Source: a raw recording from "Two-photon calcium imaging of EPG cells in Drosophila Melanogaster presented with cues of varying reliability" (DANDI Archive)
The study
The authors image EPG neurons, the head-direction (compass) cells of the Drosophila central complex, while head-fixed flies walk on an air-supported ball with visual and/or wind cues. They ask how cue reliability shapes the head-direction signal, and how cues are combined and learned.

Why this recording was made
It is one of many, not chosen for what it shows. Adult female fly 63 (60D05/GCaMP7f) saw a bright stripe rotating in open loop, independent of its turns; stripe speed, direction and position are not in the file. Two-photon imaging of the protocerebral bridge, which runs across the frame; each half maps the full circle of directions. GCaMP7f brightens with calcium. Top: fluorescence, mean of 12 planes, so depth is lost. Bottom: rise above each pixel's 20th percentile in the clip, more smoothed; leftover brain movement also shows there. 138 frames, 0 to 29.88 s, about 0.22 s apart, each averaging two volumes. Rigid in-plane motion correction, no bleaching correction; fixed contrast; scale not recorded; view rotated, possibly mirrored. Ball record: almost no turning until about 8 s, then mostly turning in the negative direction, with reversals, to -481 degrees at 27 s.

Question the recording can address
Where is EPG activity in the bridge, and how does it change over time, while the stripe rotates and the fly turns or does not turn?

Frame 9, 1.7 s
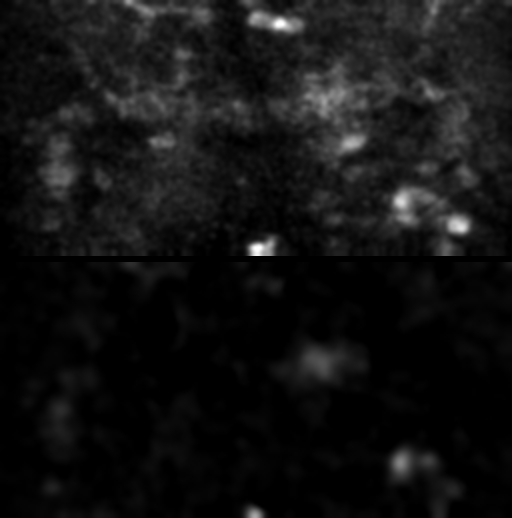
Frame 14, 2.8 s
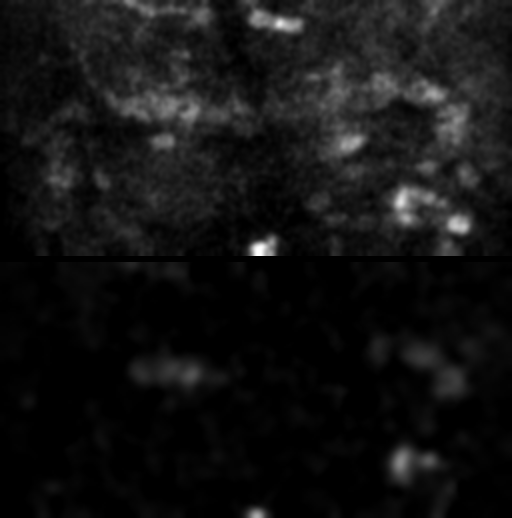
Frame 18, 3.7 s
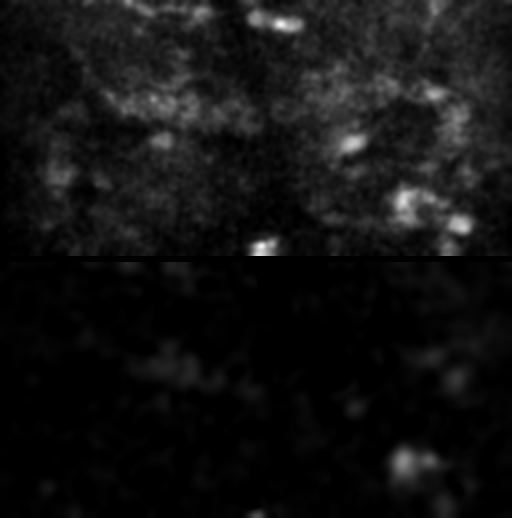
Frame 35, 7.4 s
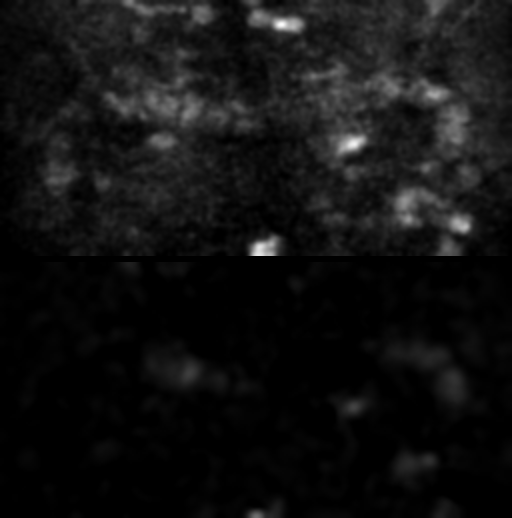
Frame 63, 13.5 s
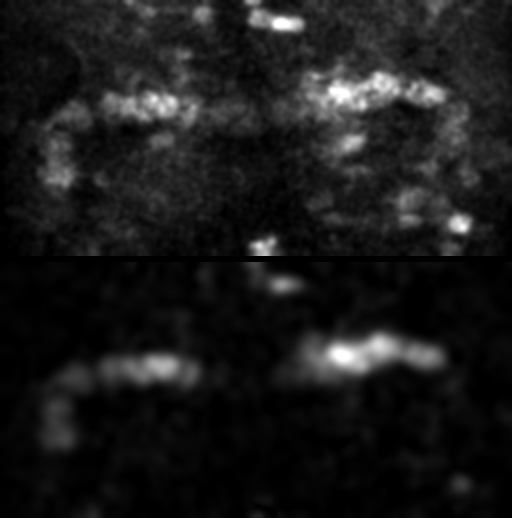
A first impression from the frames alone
EPG bump gain switches up within about one frame without disturbing the lap timing. Seen: at 8.5 s the paired bump is barely visible. By 9.4 s the inner-arm copy is strong, by 10.0 s both copies are near the top of the display, and the signal returns at this level on every later lap. The middle-arm site still switches on at about 5.9, 9.7 and 13.4 s, so the lap stays near 3.8 s. Background: the ball barely turned until about 8 s; the notes give roughly 5 degrees by 9 s and 46 by 10 s. Inference: gain and position look separately controlled. The rise is abrupt, bridge-wide and sustained despite irregular turning, so it looks more like a state switch (walking onset, arousal, attention or modulatory release) than a graded turning signal. The curved structure outside the bridge does not step up with it, which argues against a focus change. Only one such transition occurs in the clip.

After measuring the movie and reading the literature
Fly compass signal brightens as turning begins
While a stripe circled a fly that was hardly turning, its compass signal followed the stripe faintly; within about a second of the fly starting to turn, the signal grew roughly four- to five-fold without losing its place, and it did so again in a second recording of the same fly.

EPG neurons carry the fly's compass as a bump of activity, seen twice in the bridge. Here a stripe circled a fly that for eight seconds hardly turned. What triggers the change below cannot be tested from this file: forward speed, full-rate ball data and the stripe log are missing.

A faint bump was already there. Before 9.2 s it circled every 3.79 s, and its frames matched later laps at the same phase (r = 0.78). So the stripe already set bump position at rest. Then it grew: gain went from 0.19 to 0.50 in one frame (9.38 s) and 0.88 within five, a 3.7- to 5.2-fold change depending on baseline. Lap intervals stayed at 3.71-3.93 s across the step. All five bridge zones brightened as the bump reached them.

Focus change is unlikely but not fully excluded, since 12 planes are averaged. The half-pixel wobble at onset reversed while gain stayed, and three outside structures moved under 5%; but a dark strip and one round body rose about 16%. Averaging two volumes per frame limits timing to 0.22 s. Display scaling cannot make a step that is present in raw units.

Heading moves from -5 to -46 degrees between 9 and 10 s, so the step falls within a second of turning onset. The same fly repeats it at 1.7 s in a second clip (x4.0), excluding a fixed-time cause. Across clips containing a rest, amplitude is higher on leaving it in 4 of 4 (3 flies), but only fly 63 shows the large step. Fly 68 falls partly, to 0.6, and recovers; fly 43 rises in stages. Flies 64 and 65 barely rest and cannot test it.

Against my reading: fly 68 regains full gain with 2 deg/s of turning and fly 43 brightens before it turns, so turning may not be the trigger. Fly 65 starts with low gain while turning. Shifting speed in time matches the speed-gain correlation in 3 of 26 shifts, so it is weak evidence alone.

After the step, gain is unrelated to turning speed (rho 0.03) and stays high in a two-second pause of the second clip. That suits a state, but a speed curve that saturates early would look alike.

The core is known. Fisher and colleagues report EPG amplitude rising with turning speed, largely dependent on ExR2 dopamine neurons; Turner-Evans and colleagues show a modest graded rise in the bridge. The source text I read does not report it; Extended Data Fig. 7 was not available. What remains is the form, in one fly: position cue-locked at rest, amplitude stepping to a plateau near movement onset.

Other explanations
1. Graded turning-speed signal that saturates at low speed. For: published; rho 0.66 over all bins of the main clip (but see shift test). Against: rho 0.03 after the step in the main clip, 0.26 n.s. in the same fly's second clip; no clear drop in its 2 s with no turning (0.98). About 30%; not separable from a state switch here.
2. Arousal or forward walking, before turning. For: flies 68 and 43 rise up to about 1 s before net turning. Against: forward speed missing, alignment unchecked. About 25%; overlaps the favoured reading.
3. Focus or z shift. For: half-raw-pixel wobble at frames 43-44; dark strip and one round body rise about 16%; 12 planes are averaged, so depth cannot be checked. Against: wobble reverses while gain stays; two bodies and the curved structure move under 5%; the pattern keeps travelling; the second clip repeats it. About 4%.
4. Stimulus change at 9 s. For: no stripe log. Against: faint bump already circles at the same period and phase; second clip steps at 1.7 s; protocol gives constant brightness. About 5%.
5. Display or baseline scaling. Cannot make the step, which is in raw top-panel units, but changes its size (3.7x to 5.2x). About 1%.
6. Learning of the stripe. Against: published time scale is minutes; reverses in fly 68. About 3%.

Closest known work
Nearest: PMC9729112 (Fisher 2022, opened). EPG bump amplitude correlates with rotational speed, said to confirm earlier reports; ExR2 dopamine neurons scale with turning and raise amplitude; silencing nearly abolishes the correlation. Same: amplitude rises with movement in 60D05 EPG cells. Differs: a session-wide correlation in the ellipsoid body. Left as new: only the time course of single onsets in the bridge, with position held to a fast open-loop stripe and a plateau afterwards, in one fly.
PMC5440168 (Turner-Evans 2017, opened): EPG transients in the bridge grow modestly with turning speed (about 0.5-0.7e-3 s/deg). Same structure; graded and small, no onset step in the passages seen.
PMC10881393 (opened): excludes standing times; not reported in the passages seen.
PMC12724720 (opened): motor-locked global dopamine in the ring; no such step in the passages seen.
PMC5779612 (abstract only): helicon cells respond to vision and gate locomotion; possible route, untested.

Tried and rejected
Strict one-frame switch: rejected, tau about 0.49 s. Unwrapped linear phase: failed after the step (1.6 deg/s) because the bump dwells and jumps; lap fit, half-rise times and template phase used instead. Curved structure as a perfect control: it drifts from about 300 to 197 units over the first 9 s and is noisy later. Best-phase dip at frame 73 (0.81): template mismatch, since expected-phase gain is 1.01 there. Speed-gain p values taken at face value: rejected after circular shifts. Bodies at top and lower right, which brighten later, were not used as static controls; that they are cell bodies is inferred.

